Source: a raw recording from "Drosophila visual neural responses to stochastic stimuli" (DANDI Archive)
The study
The authors alter ion channel expression in single cell types of the fly motion-detection circuit and ask how the timing of excitatory and inhibitory inputs relates to the speed tuning of the direction-selective T4 (light edges) and T5 (dark edges) cells. T4 receives excitation from Mi1 and Tm3 and inhibition from Mi4 and CT1.

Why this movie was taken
It is one of many recordings across manipulated and control flies, not chosen for its content. A living female Drosophila overexpresses the potassium channel slowpoke in Mi1; the imaged cells are T4 and T5 in the optic lobe, expressing GCaMP6f (brighter when calcium rises), under two-photon excitation at 930 nm. Left: fluorescence, fixed contrast. Right: dF/F against each pixel's 25th percentile in this clip, -78.7% (black) to +321.9% (white), so no change is dark grey. 195 frames, 0 to 59.69 s, each averaging 4 raw frames at a stated 13 Hz (about 0.31 s; the series header says 3 Hz, taken as an error), so faster events are blurred. Stored frames appear already motion-corrected: black margins and jumps may occur, and 23 raw frames were shifted back. Stripes or uniform flicker are probably stray stimulus light. The session included random gratings, but what was shown in this clip and when is not stored. Scale and orientation unknown; no structures are labelled.

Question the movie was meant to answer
Do T4/T5 signals change during visual stimulation in this genotype, and where and when?

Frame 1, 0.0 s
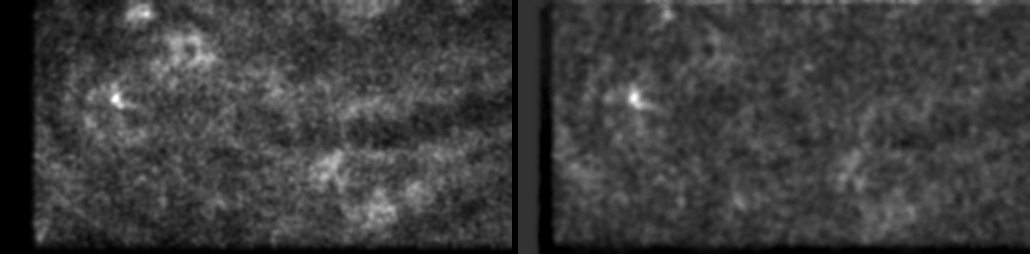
T4 and T5 are the first direction-selective cells in the fly's motion pathway. Each T4 dendrite in the medulla pools neighbouring points in space: Mi1 and Tm3 excite it, while Mi4 and CT1 inhibit it, and the relative timing of these inputs helps set which direction and speed it prefers. T5 does the equivalent for dark edges in the lobula, and both send axons to the lobula plate. Here Mi1 carries extra slowpoke, a calcium-activated potassium channel that probably alters how quickly its depolarization ends, and so the excitation reaching T4. T5 does not rely on Mi1 in the same way, but the two cannot be told apart here. GCaMP6f reports the calcium that follows depolarization, more slowly than the voltage itself.

At the start, most of the labelled neurites sit near their low-calcium baseline: their fluorescence is weak and patchy, and dF/F is close to dark grey. One small process is clearly above its own baseline, a compact bright spot with a short tail, probably a neurite or terminal with raised calcium. A ring-like profile nearby and patches across the field are only faintly elevated. Whether a stimulus or spontaneous activity drives that spot cannot be known from one frame.

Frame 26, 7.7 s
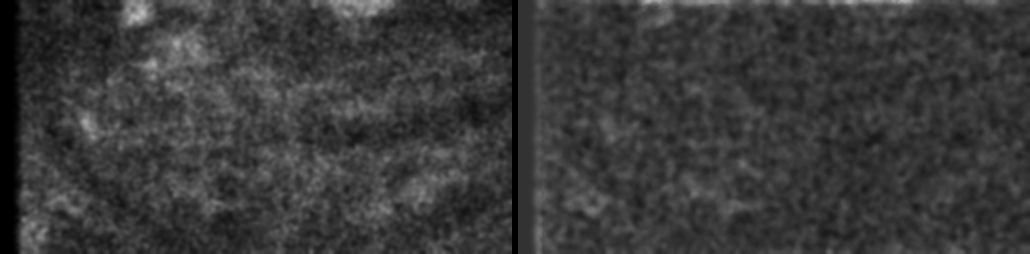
The T4/T5 neurites spend most of this interval near low calcium, with no sustained or field-wide response. The bright process from the start is gone by 0.3 s, while a different spot beside the ring-like profile becomes bright at 0.3-0.6 s and fades by 1.2 s; the lower patches fade more gradually. Two brief, separate calcium transients would fit, since GCaMP6f can lose much of its signal in a few tenths of a second. The ring-like profile loses its outline over the same time, however, so the tissue may also have moved in depth. Three of four other flies recorded with the same protocol start slightly raised and decline over the first 2-3 s, so the onset of imaging or of the display may contribute.

Around 6.5 s, oblique fibre-like processes appear beside the neuropil while a previously steady bright profile disappears and some areas fall below baseline; by 6.8 s the earlier layout is back. Different anatomy coming and going together points to the brain shifting briefly through the focal plane, perhaps as the fly moved, rather than to those neurites firing. No bright group of terminals appears during this displacement. Only weak local elevations remain by 7.7 s, so nothing here can be assigned to a stimulus or to slowpoke in Mi1.

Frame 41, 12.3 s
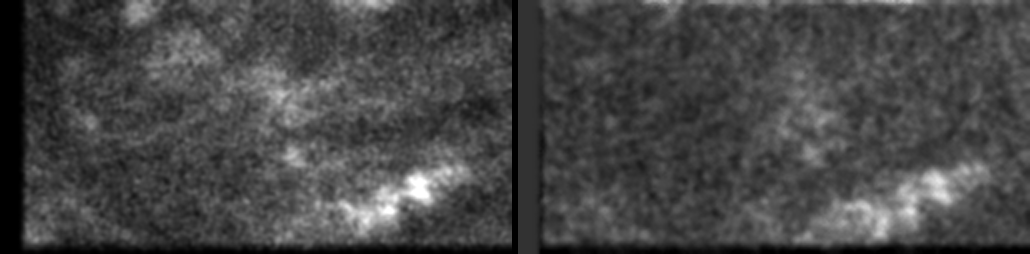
T4/T5 neurites now give their first strong response, and it travels: each neighbouring group lights up as the previous one fades. A compact profile on the curved inner side of the neuropil rises at 11.1 s and is very bright at 11.4 s; a bead-like cluster, probably varicosities or fine branches, replaces it at 11.7 s; a group farther along the lower neuropil follows at 12.0 s; and by 12.3 s an elongated band well across the field is strongly elevated. T4 and T5 arbors keep the map of visual space, so a moving edge would excite successive groups in this way. Four other flies recorded with the same protocol, including a control without slowpoke in Mi1, also respond strongly at 11-14 s, and in that control and one fly of this genotype the activity runs in the same order. A stimulus locked to the recording is therefore the likely cause, although its identity is not stored.

Each group clears within about 0.6 s. That is not too fast for this indicator, because equally bright terminals in the control lose most of their signal in 0.6 s while the tissue stays still. The brain does shift slightly at 11.4-11.7 s, and movement may have brought the thin curved process beside the cluster into view. By contrast, the larger displacement at 8.9-9.2 s, when landmarks vanished and areas fell below baseline, produced no such bright groups.

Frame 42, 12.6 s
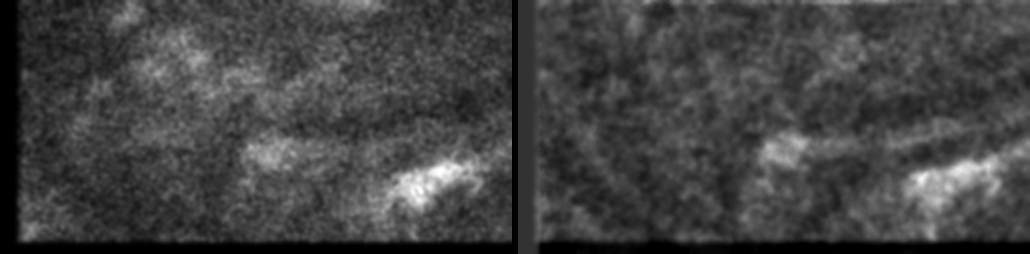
The response keeps advancing along the T4/T5 terminals toward the field edge. In one 0.3 s step the band's trailing, lower end drops out while its leading part stays bright, as expected if an edge crossing the visual field excites the next columns in the retinotopic row. The loss behind the front fits GCaMP6f clearing as calcium is pumped out, because T4/T5 terminals in the control fly dim as quickly without moving.

Nearer the middle, beside the inner end of the dark band, a compact profile with a faint tail rises above baseline, and a thin process appears alongside the dark band. Another fly of the same genotype also activates an inner group here while its outer band is bright, so a second layer or group responding to the same stimulus is plausible. The tissue has shifted a little again, so the thin process may owe part of its visibility to a change of focal plane, but that would not by itself move the bright front in steady order.

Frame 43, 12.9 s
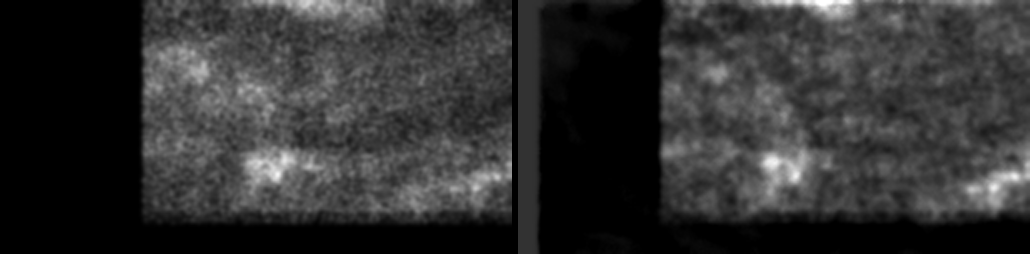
The T4/T5 response reaches the field edge while the brain moves sharply within the head. Registration had to displace the tissue by roughly a quarter of the field's width, leaving the margin beside the neuropil without data rather than with low calcium. The strong band is now a short segment at the field edge, which is where the travelling response should be after the previous two steps. A fly pushing with its legs or contracting head muscles could cause the movement; another fly of this genotype also jerked during the response at about 12 s, so the fly may have been reacting to the moving scene, though this is a guess.

The compact profile nearer the middle brightens further, now as a few bead-like spots, and another profile rises at the upper border. Calcium building up in a group of varicosities would fit the compact profile's rise over two frames. The upper-border profile is less secure, because a large displacement can bring different anatomy there.

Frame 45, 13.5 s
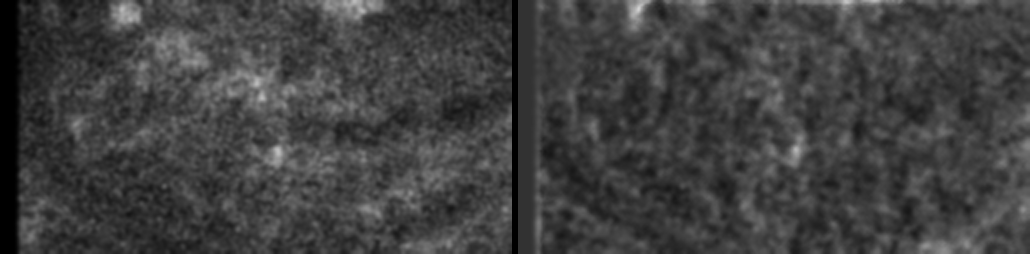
The travelling T4/T5 response ends and most neurites return to near baseline as the brain settles back. The segment at the field edge is weak by 13.2 s and nearly gone by 13.5 s, consistent with the response leaving the imaged part of the retinotopic map and calcium being cleared behind it; two other flies of this genotype lose or carry their bright groups toward the same edge at about this time. By 13.2 s the neuropil beside the old data-free margin is visible again, and the beaded cluster nearer the middle has dwindled to two faint streaks; by 13.5 s one small spot stays slightly elevated.

Because the tissue was still moving, how much each signal fell through clearance and how much through refocusing cannot be separated in these two frames. A profile in the central patch is bright at 13.2 s and dim at 13.5 s; a brief calcium transient or leftover motion could explain it.

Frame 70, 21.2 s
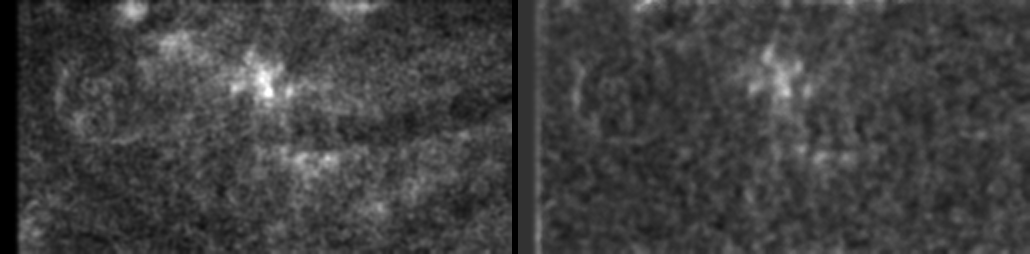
T4/T5 neurites in the central patch now show repeated local activity, distinct from the travelling response. With the tissue roughly in place, the patch brightens compactly by 16.0 s, is close to baseline at 17.2 s, stays weakly and diffusely elevated at 18.8 and 20.0 s, then is strong and branched at 21.2 s. A second, beaded group across the dark, weakly labelled band emerges faintly by about 20 s, is strongest at 20.6-20.9 s and already weaker at 21.2 s, so it peaks slightly before the patch. Repeated depolarization, with GCaMP6f falling as calcium is cleared, would fit. The patch's return also makes a real transient at 13.2 s more plausible than I allowed.

The two groups rise and fall partly together, so neighbouring arbors or layers may share input, driven by a stimulus or spontaneously. However, a curved outline toward the data-free margin sharpens at 21.2 s, and the patch has a different shape than at 16.0 s, so a small depth shift probably contributes. The control fly is quiet over this period and only some other flies are raised, so stimulus locking is not established here, and an effect of slowpoke in Mi1 cannot be judged.

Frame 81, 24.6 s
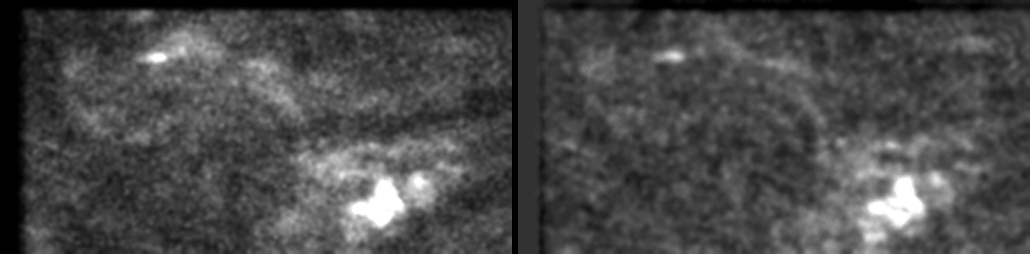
The T4/T5 neurites first fluctuate locally, then give a second travelling response. Until 23.4 s the layout holds and the central patch changes in place: it weakens slightly by 22.2-22.5 s and recovers at 22.8 s, while the beaded group across the dark band fades and then sharpens into a few bright spots. The two still vary partly together, so shared input remains possible, as do separate changes in neighbouring neurites.

From 23.4 s a compact process on the curved inner side of the neuropil brightens, followed by a beaded cluster in the lower neuropil at 24.0 s, an elongated group farther along at 24.3 s, and a saturated one farther still at 24.6 s, with the surrounding neuropil raised. This repeats the places, order and pace of 11.4-12.3 s. The other two flies of this genotype and the control also respond at 24-25 s with activity moving the same way, so a second sweep of the stimulus in the same direction is the likely cause. The tissue shifts somewhat at 24.0-24.6 s, and the curved, fibre-like outlines near the central patch may come from that, but a focus change alone would not time the same sequence alike in separate flies.

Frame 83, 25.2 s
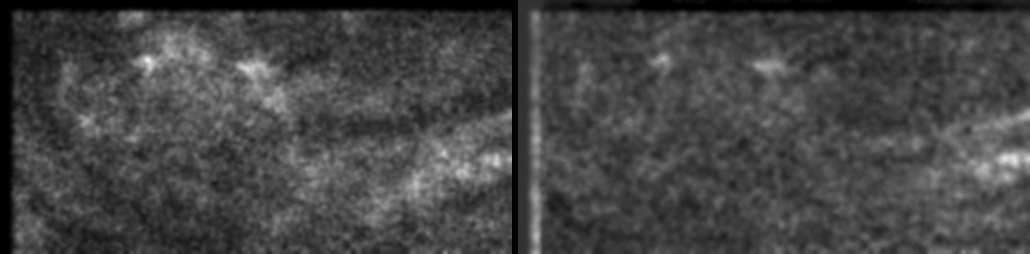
The T4/T5 response continues outward along the lower neuropil and reaches the field edge. The saturated cluster is replaced at 24.9 s by a broad strip of raised neuropil farther along, and by 25.2 s the activity has narrowed to streaks and spots at the edge. The order matches 12.3-12.9 s, as expected if an edge again crosses the visual field in the same direction and excites successive retinotopic terminals. The cluster's loss within 0.3-0.6 s is within what T4/T5 terminals show in the control fly, where the tissue is still. The anatomy settles over these frames, so leftover movement may sharpen or blur individual spots without explaining the advance.

In the curved neuropil across the dark band, one compact profile dims stepwise near the same place, which could be calcium clearing from a terminal. A rounded profile toward the data-free margin is faint at 24.6 s, bright at 24.9 s and faint again by 25.2 s, and another spot rises farther along the arc at 25.2 s. These could be brief activations or small focus changes; single-frame appearances cannot separate them.

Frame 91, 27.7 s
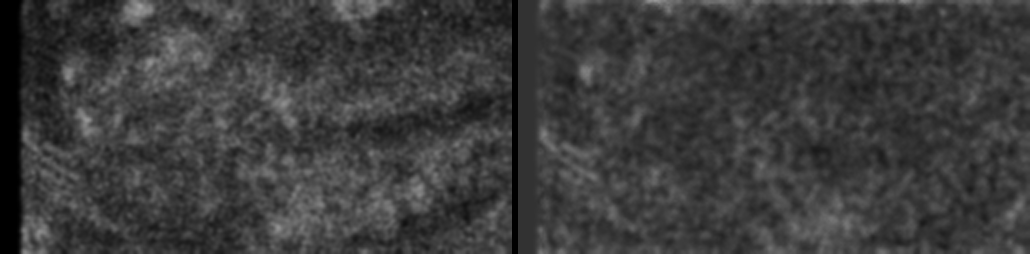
The T4/T5 neurites return to near-baseline signal after the second travelling response, and the brain settles into a slightly different position. The strip at the field edge loses its strong signal by 25.5 s and stays quiet, as expected once the response has left the imaged part of the visual map and calcium is cleared.

The two bright profiles on the arc vanish at 25.5 s and both return in place, more weakly, at 26.2 s, then fade. Paired calcium transients from shared input could do this, but so could tissue rocking in depth. At 26.8 s the first profile is bright again in fluorescence yet barely above its own baseline, so it is probably bright much of the time. That weakens the idea of separate activations.

Fine parallel fibres sharpen at the edge of the neuropil by 27.4-27.7 s, probably axons or other processes entering focus. A faint, diffuse rise in the lower neuropil at 27.7 s could be weak activity, but one frame cannot show it.

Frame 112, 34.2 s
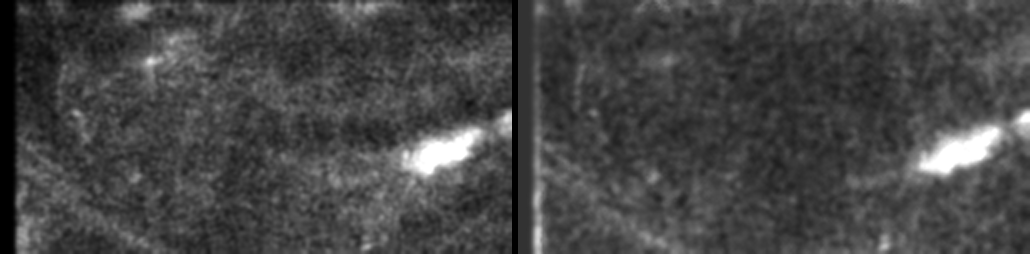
After about five quiet seconds, the T4/T5 terminals respond strongly again, this time starting from the field edge. The faint rise in the lower neuropil at 27.7 s is gone by 28.9 s, so it gives no support for sustained activity. The ring-like upper patch sharpens in fluorescence around 29-31 s with little dF/F change, which fits a focus shift or at most weak calcium entry, and the oblique fibres strengthen by 32.0 s, suggesting slow drift in depth.

At 33.2 s a thin process brightens in the lower corner at the field edge; at 33.5 s a spot appears at the edge just below the dark band; at 33.8 s it extends inward; and by 34.2 s a saturated, elongated profile lies farther in along the band. The activity is moving opposite to the responses at 12 and 24 s, and in a strip next to the one they used, closer to the dark band. T4/T5 subtypes with opposite preferred directions terminate in adjacent lobula plate layers, front-to-back in layer 1 and back-to-front in layer 2 (PMC5582866), so a stimulus moving the other way would probably recruit this neighbouring layer. The tissue hardly shifts from 33.2 to 34.2 s, and the other flies, including the control, respond at 33-35 s too. Strong calcium entry is therefore much more likely than a bright structure coming into focus.

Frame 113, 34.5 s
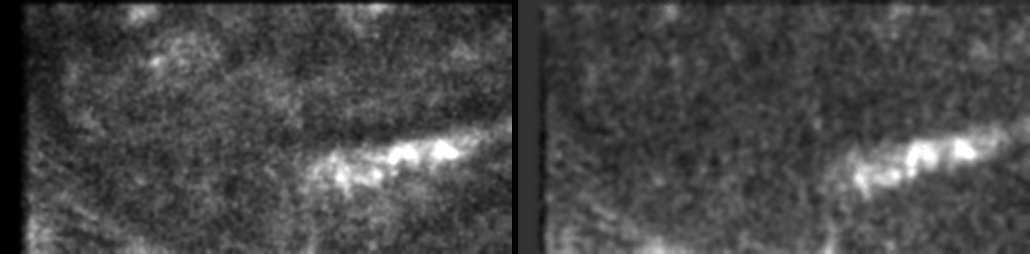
The response in the T4/T5 terminal layer beside the dark band advances inward and now resolves into a row of separate knots, which look like axon terminals or varicosities lying side by side. In one 0.3 s step the solid, saturated profile gives way to several strong spots joined by weaker signal; the row reaches farther toward the middle, where there was only a faint streak, while the profile beyond it at the field edge falls away. Inner terminals rising as outer ones clear is what a stimulus moving across the retinotopic row should produce, in the direction opposite to the responses at 12 and 24 s.

GCaMP6f can lose a signal this large that quickly in T4/T5: bright points in the control fly fall by about half or more within two such steps while the tissue stays still. Here the tissue moves only slightly, and new short processes at the lower border may be axons joining the layer. The "bundle" I suggested at 34.2 s is better read as a layer of active terminals.

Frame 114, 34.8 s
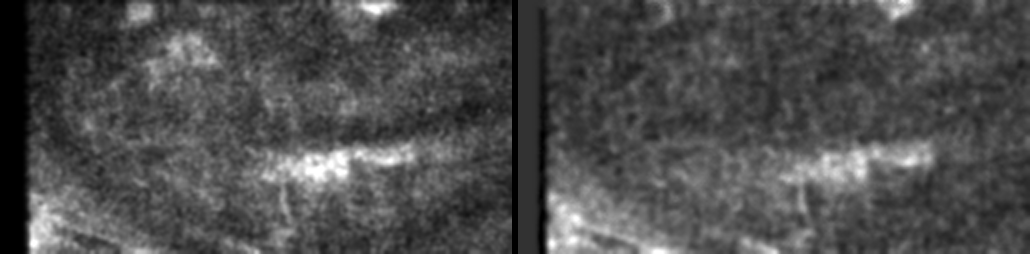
The response moves a further step inward along the T4/T5 terminal layer. The outer knots drop to near baseline, the inner part stays raised but less strongly, and a thin process now runs up to the row from the lower border. This process is probably a neurite or axon joining the layer, and the short process at 34.5 s was likely part of it; calcium entering its terminals could make it visible.

The lower corner neuropil, its oblique fibres and a profile at the upper border all brighten in the same step. Another fly of this genotype brightens in the corresponding lower corner while its own band moves inward at 34.5-35.1 s, so some of these scattered changes may be real activity in processes outside the layer, such as axons or dendrites seeing the same stimulus. A small tilt of the tissue could add to them, but the band's steady advance, shared with other flies, points to stimulus-driven calcium entry rather than to the layer sliding through focus.

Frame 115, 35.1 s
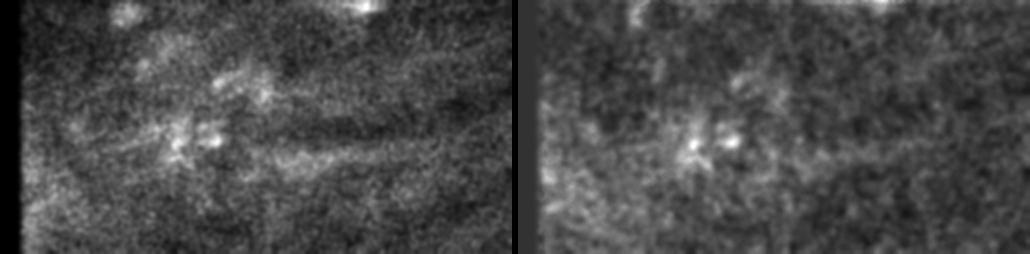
The T4/T5 response has passed the inner end of the terminal row and now occupies neurites nearer the middle. In one 0.3 s step the bright row falls to a faint strip barely above its own baseline, the thin process running to it disappears, and beyond its inner end, where there was little signal, a cluster of compact spots and short branches rises, probably varicosities or terminals, with a weaker beaded group above it. This is the fourth inward step since the activity entered at the field edge, and the flies of this genotype and the control also carry activity in this direction at 34-35 s.

A stimulus edge reaching columns farther along the visual map explains the order, with GCaMP6f decay dimming the terminals behind it. The tissue does move sideways in this step, so the loss of fine fibres in the lower corner is probably partly a change of focal plane. The direction is the reverse of 12 and 24 s, which argues against the brain simply retracing one habitual movement.

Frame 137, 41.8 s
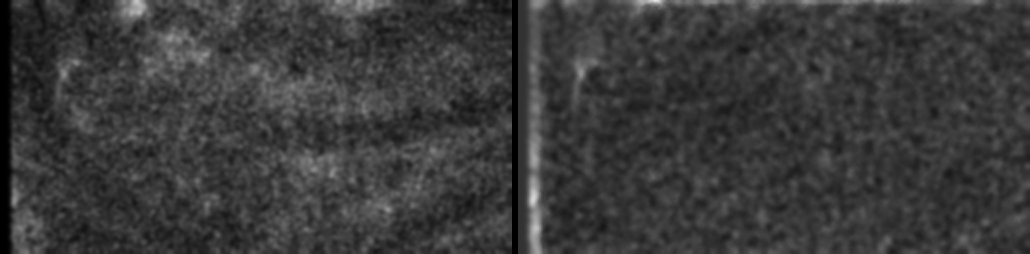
The inward response runs out, and the T4/T5 central patch then shows modest, local changes. At 35.4-35.7 s activity lies along the curved inner side of the neuropil and the upper patches; it fades by 36.6 s as the response leaves the imaged map and calcium clears, with the earlier layout in place.

From 36.0 to 40.6 s the dark band and upper profiles hold while the patch rises and falls: bright at 36.0 s, near baseline at 36.6 s, raised at 37.2 s, weaker at 38.5 s, strongest at 39.4-39.7 s, more diffuse at 40.6 s and near baseline by 41.8 s. A compact group across the dark band rises most clearly at 39.4-40.0 s and also fades. Shared input could explain this partial overlap, but so could small focus changes.

At 41.8 s a thin, forked process brightens near the data-free margin, where a faint outline already lay. That could be calcium entering one neurite or its sharpening in focus; the bright margin itself is a registration edge. The tissue drifts slowly sideways. No travelling response appears here, and the control fly is quiet at these times, so the patch cannot be tied to a stimulus.

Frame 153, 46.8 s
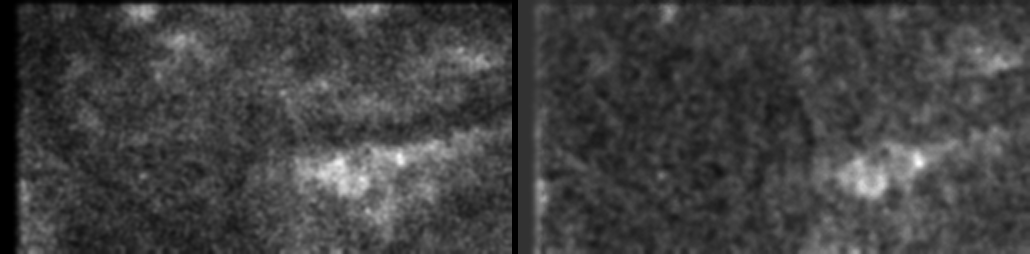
The T4/T5 terminals beside the dark band respond strongly again, with activity entering from the field edge as it did at 33 s. They stay near baseline through 45.5 s, apart from a faint rise at 45.2 s in a field-wide mottled frame. A weak signal appears in the lower corner at 45.8 s; at 46.2 s the band brightens at the edge, at 46.5 s it is stronger and reaches farther in, and by 46.8 s joined, lobed profiles, probably clustered terminals or varicosities, lie nearer the middle while the outer part has thinned to a strip. A weaker group rises across the band near the field edge. The other flies, including the control, respond at about 46 s, and those of this genotype and the control show the same inward direction, so a second stimulus sweep this way is the likely cause. The tissue shifts between these frames, which may blur the details.

Earlier, the forked process weakens in place and is lost by 45.2 s, through calcium clearance or slow defocus. An oblique process conspicuous only at 43.4 s probably crossed focus. Two upper patches strengthen at 45.5 s and weaken from 45.8 s, just before the band responds.

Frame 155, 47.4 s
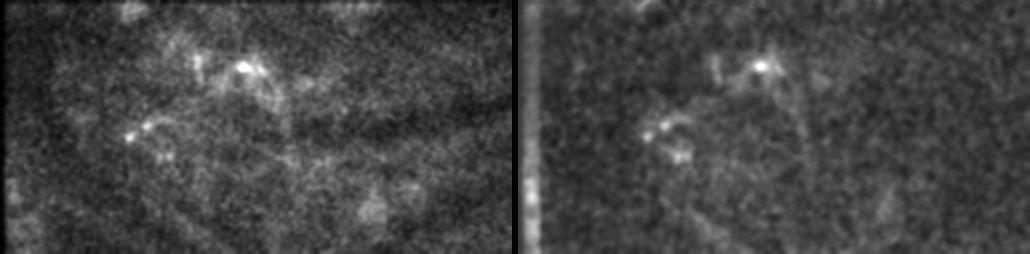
The T4/T5 response moves off the terminal band and onto neurites along the curved inner side of the neuropil. At 47.1 s the group below the band is weaker and more diffuse but still roughly in place, as expected if calcium is being cleared, while two patches across the band rise modestly. By 47.4 s the group is near baseline, and a very bright spot sits on a curved process that runs down past the band's inner end, with a small beaded cluster farther in, probably varicosities on fine branches.

This band-then-inner-beads order repeats 34.2-35.4 s and runs opposite to 12 and 24 s. The other flies of this genotype and the control also carry activity inward at 46-47.4 s, so calcium entry as a stimulus reaches the next part of the visual map is the best explanation. The tissue shifts sideways between 47.1 and 47.4 s, and the curved process may have come partly into focus, so the brightness of any one spot is less secure than the sequence.

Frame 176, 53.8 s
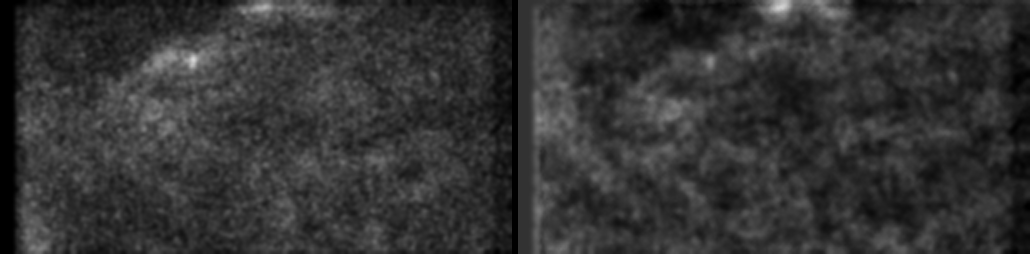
The T4/T5 response finishes on the inner side of the neuropil, most neurites then return to near baseline, and a large brain movement ends the interval. At 47.7 s the ring-like upper patch is very bright and small beads light along the arc toward the data-free margin, the last step of the inward sequence. By 48.6 s these have faded, as calcium clearance would predict, while the curved process stays visible with little dF/F rise and fades by 49.5 s as the tissue resettles.

A compact spot beside the ring-like patch, already faintly visible at 49.5 s, brightens at 50.5 s and blends back by 51.7 s while the dark band holds. Brief calcium entry into one terminal or varicosity is possible, but this spot has brightened repeatedly since the start, sometimes with little dF/F change, so it may be a steadily bright profile moving in and out of focus. The oblique fibres sharpen from 51.7 to 52.9 s alongside a nearby spot that strengthens, so slow drift into focus probably explains both.

At 53.8 s the dark band and fibres vanish together and a bright arc takes over near the upper border. The fly probably moved; the below-baseline areas reflect displaced anatomy, not inhibition from Mi4 or CT1.

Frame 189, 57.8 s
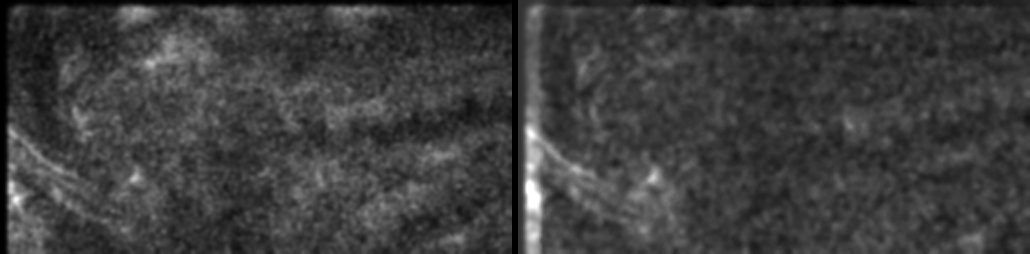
The brain stays displaced for over a second, then settles back, leaving most T4/T5 neurites near their low-calcium baseline. From 53.8 to 55.1 s the arc becomes a compact, hooked profile with raised dF/F, while the dark band stays indistinct. By 56.0 s the band, ring-like upper patch and upper profiles are back together and the below-baseline areas are gone, which supports displaced anatomy rather than inhibition. The hooked profile could have held raised calcium, but it gives way to the ring-like patch as the layout returns, so it was probably that neuropil cut at another depth. This long displacement brings no saturated group of terminals into view, which makes movement an unlikely source of the strong travelling responses earlier.

The oblique fibres, probably axons, also return by 56.0 s. They weaken at 57.2 s and are sharpest at 57.8 s, while the spot beside them stays moderately elevated in place. Their joint return, as before the movement, favours slow drift into a focal plane rarely sampled earlier; sustained calcium in the spot remains possible. No field-wide response appears.

